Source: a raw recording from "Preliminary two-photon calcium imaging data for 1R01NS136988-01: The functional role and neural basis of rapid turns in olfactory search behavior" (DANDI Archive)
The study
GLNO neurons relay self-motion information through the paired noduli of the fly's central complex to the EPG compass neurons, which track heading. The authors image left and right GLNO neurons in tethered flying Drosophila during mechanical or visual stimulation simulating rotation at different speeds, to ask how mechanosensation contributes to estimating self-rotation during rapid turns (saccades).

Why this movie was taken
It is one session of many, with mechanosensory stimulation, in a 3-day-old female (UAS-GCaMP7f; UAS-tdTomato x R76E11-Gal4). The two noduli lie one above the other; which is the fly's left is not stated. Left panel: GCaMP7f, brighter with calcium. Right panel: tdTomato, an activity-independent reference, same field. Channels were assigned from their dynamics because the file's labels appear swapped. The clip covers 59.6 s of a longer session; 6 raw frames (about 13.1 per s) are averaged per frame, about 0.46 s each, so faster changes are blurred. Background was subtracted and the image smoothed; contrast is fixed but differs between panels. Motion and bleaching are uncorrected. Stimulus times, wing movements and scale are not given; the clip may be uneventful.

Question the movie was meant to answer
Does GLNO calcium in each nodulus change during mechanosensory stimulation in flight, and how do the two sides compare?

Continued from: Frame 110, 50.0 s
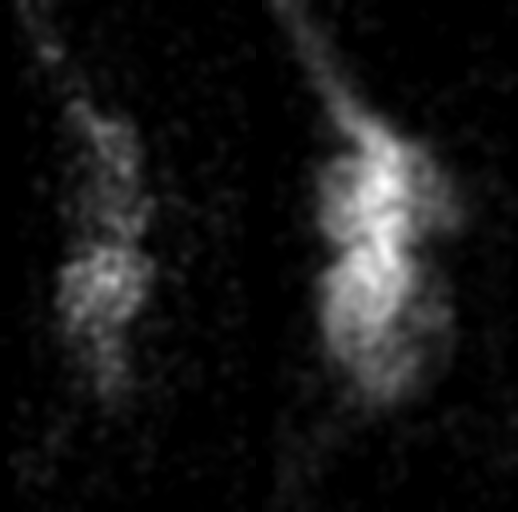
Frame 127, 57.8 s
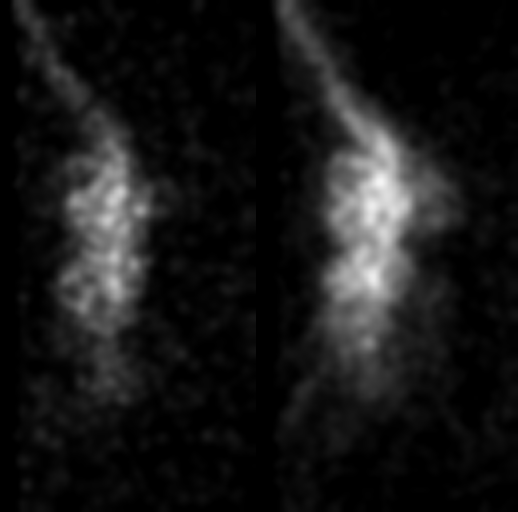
The GLNO populations fall quiet together, recover with sustained joint activity, and then the lower side holds a strong response for almost 3 s. The lower rise peaks moderately at 50.4 s and declines with the upper still quiet, leaving both dim by 51.3 and 51.8 s; a side can lose its activity without its partner being recruited at all. From 52.7 through 54.6 s the upper is strongly active while the lower stays moderate in every frame. With no reversal between frames, this is better evidence for shared drive with an upper bias than the brief overlaps at handovers, although alternation within the averaging remains possible.

At 55.0 s the lower population surges while the upper keeps a moderate signal, mostly lost by 55.5 s as GCaMP7f decay would allow. The lower then stays near its peak through 57.3 s with little sign of adaptation. A sustained rotation cue, a long turn attempt or repeated turns in one direction could hold it there.

By 57.8 s both are moderate and near balance, from shared drive or a blended handover. tdTomato falls in the lower nodulus by 57.3 s while calcium stays high there, so movement cannot have produced the plateau.

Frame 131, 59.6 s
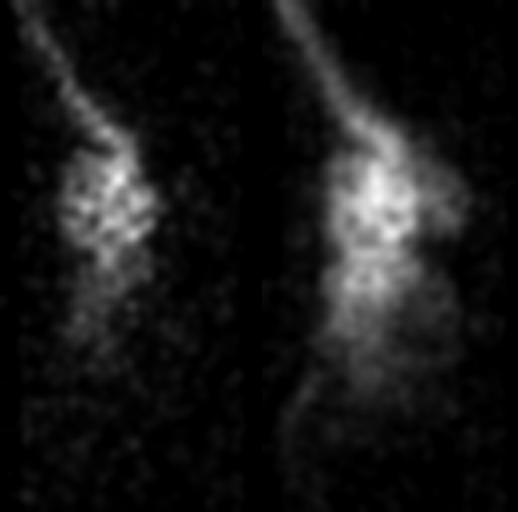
The upper GLNO population takes over, briefly weakens, then regains its lead, so a side can be re-recruited without a full surge from its partner. By 58.2 s the upper nodulus is strongly active and the lower weak, making the balance at 57.8 s more likely a handover than sustained shared drive. At 58.7 s the upper dims and the lower partly recovers, leaving both moderate. The upper leads again at 59.1 and 59.6 s as the lower fades. A weakened or briefly opposed rotation cue or turn attempt could interrupt the upper drive this way.

tdTomato changes little from 58.7 s onward, supporting a real recovery of the upper side. The bundle's GCaMP7f again strengthens with the upper side.

Over this clip, GLNO calcium is often opposed across the noduli but not strictly exclusive. Without stimulus and wing records, mechanosensory drive cannot be separated from the fly's own turn attempts.

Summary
GLNO neurons deliver self-rotation signals to the noduli, each cell to its own side (PMC6283239). In isolated brains they inhibit the PEN neurons that help shift the EPG heading signal (PMC6150698), so a left-right GLNO imbalance could encode turn direction and speed by restraining one PEN population. Here calcium repeatedly changed sides: it rose in the lower nodulus at 0.9 s, led in the upper by 2.3 s, and returned to the lower at 5.0 s. Strong lower surges came near 5.5, 11.5, 17.9, 24.3, 28.4, 30.7, 34.4, 38.1, 43.6 and 55.0 s, usually with the upper side fading. The upper side dominated between many of them, as at 12.4, 35.3, 40.3 and 59.6 s.

Opposition was not strict. Both sides were dim at 8.7-9.6, 15.1 and 51.3-51.8 s. Both were active at 47.2-48.1 s and, with an upper bias, from 52.7 to 54.6 s. Each population therefore probably needs its own excitation, with push-pull input or inhibition perhaps sharpening some handovers. The lower side stayed strongly active for about 3 s from 43.6 s and almost 3 s from 55.0 s, so drive can also be sustained.

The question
Partly. GLNO calcium clearly changes in each nodulus, and the two sides are often opposed (correlation about -0.56 over the clip). Lower peaks often look stronger, but unequal expression and focus prevent a firm comparison. tdTomato tends to rise and fall with calcium on the same side, in a pattern that suggests GCaMP7f light leaking into the reference channel, with real movement added at some moments. Both effects are smaller than the swings: the opposition remains after dividing by tdTomato (about -0.51), and the 37.1-38.1 s swap has little reference change.

The movie cannot show that mechanosensory stimulation causes these changes. Opposed noduli also appear in two other mechanosensory and two visual-motion sessions. Stimulus times and wing movements are missing, continuous flight is unconfirmed, and which nodulus is the fly's left is unknown, so turn direction cannot be assigned.

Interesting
1. The lower population sometimes loses calcium before the upper is recruited (29.3, 39.0 s), or without upper recruitment at all (50.4-51.8 s). Its drive may end independently rather than being shut off by its partner. Fairly sure of the order, less of the cause. Test: silence one side while imaging the other at full frame rate.

2. Calcium in the bundle entering the upper nodulus follows that side with a short delay and shows no dependence on the lower side, so its axons probably supply the upper nodulus. In four other flies each nodulus has its own bundle that follows its own side. The delay explains signal persisting at 38.1 and 42.2 s. Fairly sure. Test: label single GLNO neurons, or activate one side and image the bundle.

3. No fixed rhythm is evident. Some strong lower surges fall about 6.4 s apart, but intervals range from about 1.4 to 7 s, and the imbalance does not resemble itself 6.4 s later. In two visual-motion sessions the same measure finds a repeat near 12.4 s. Irregular turn attempts or an irregular stimulus could explain this session. Moderately sure. Test: align calcium with stimulus and wing records, and image without stimulation.

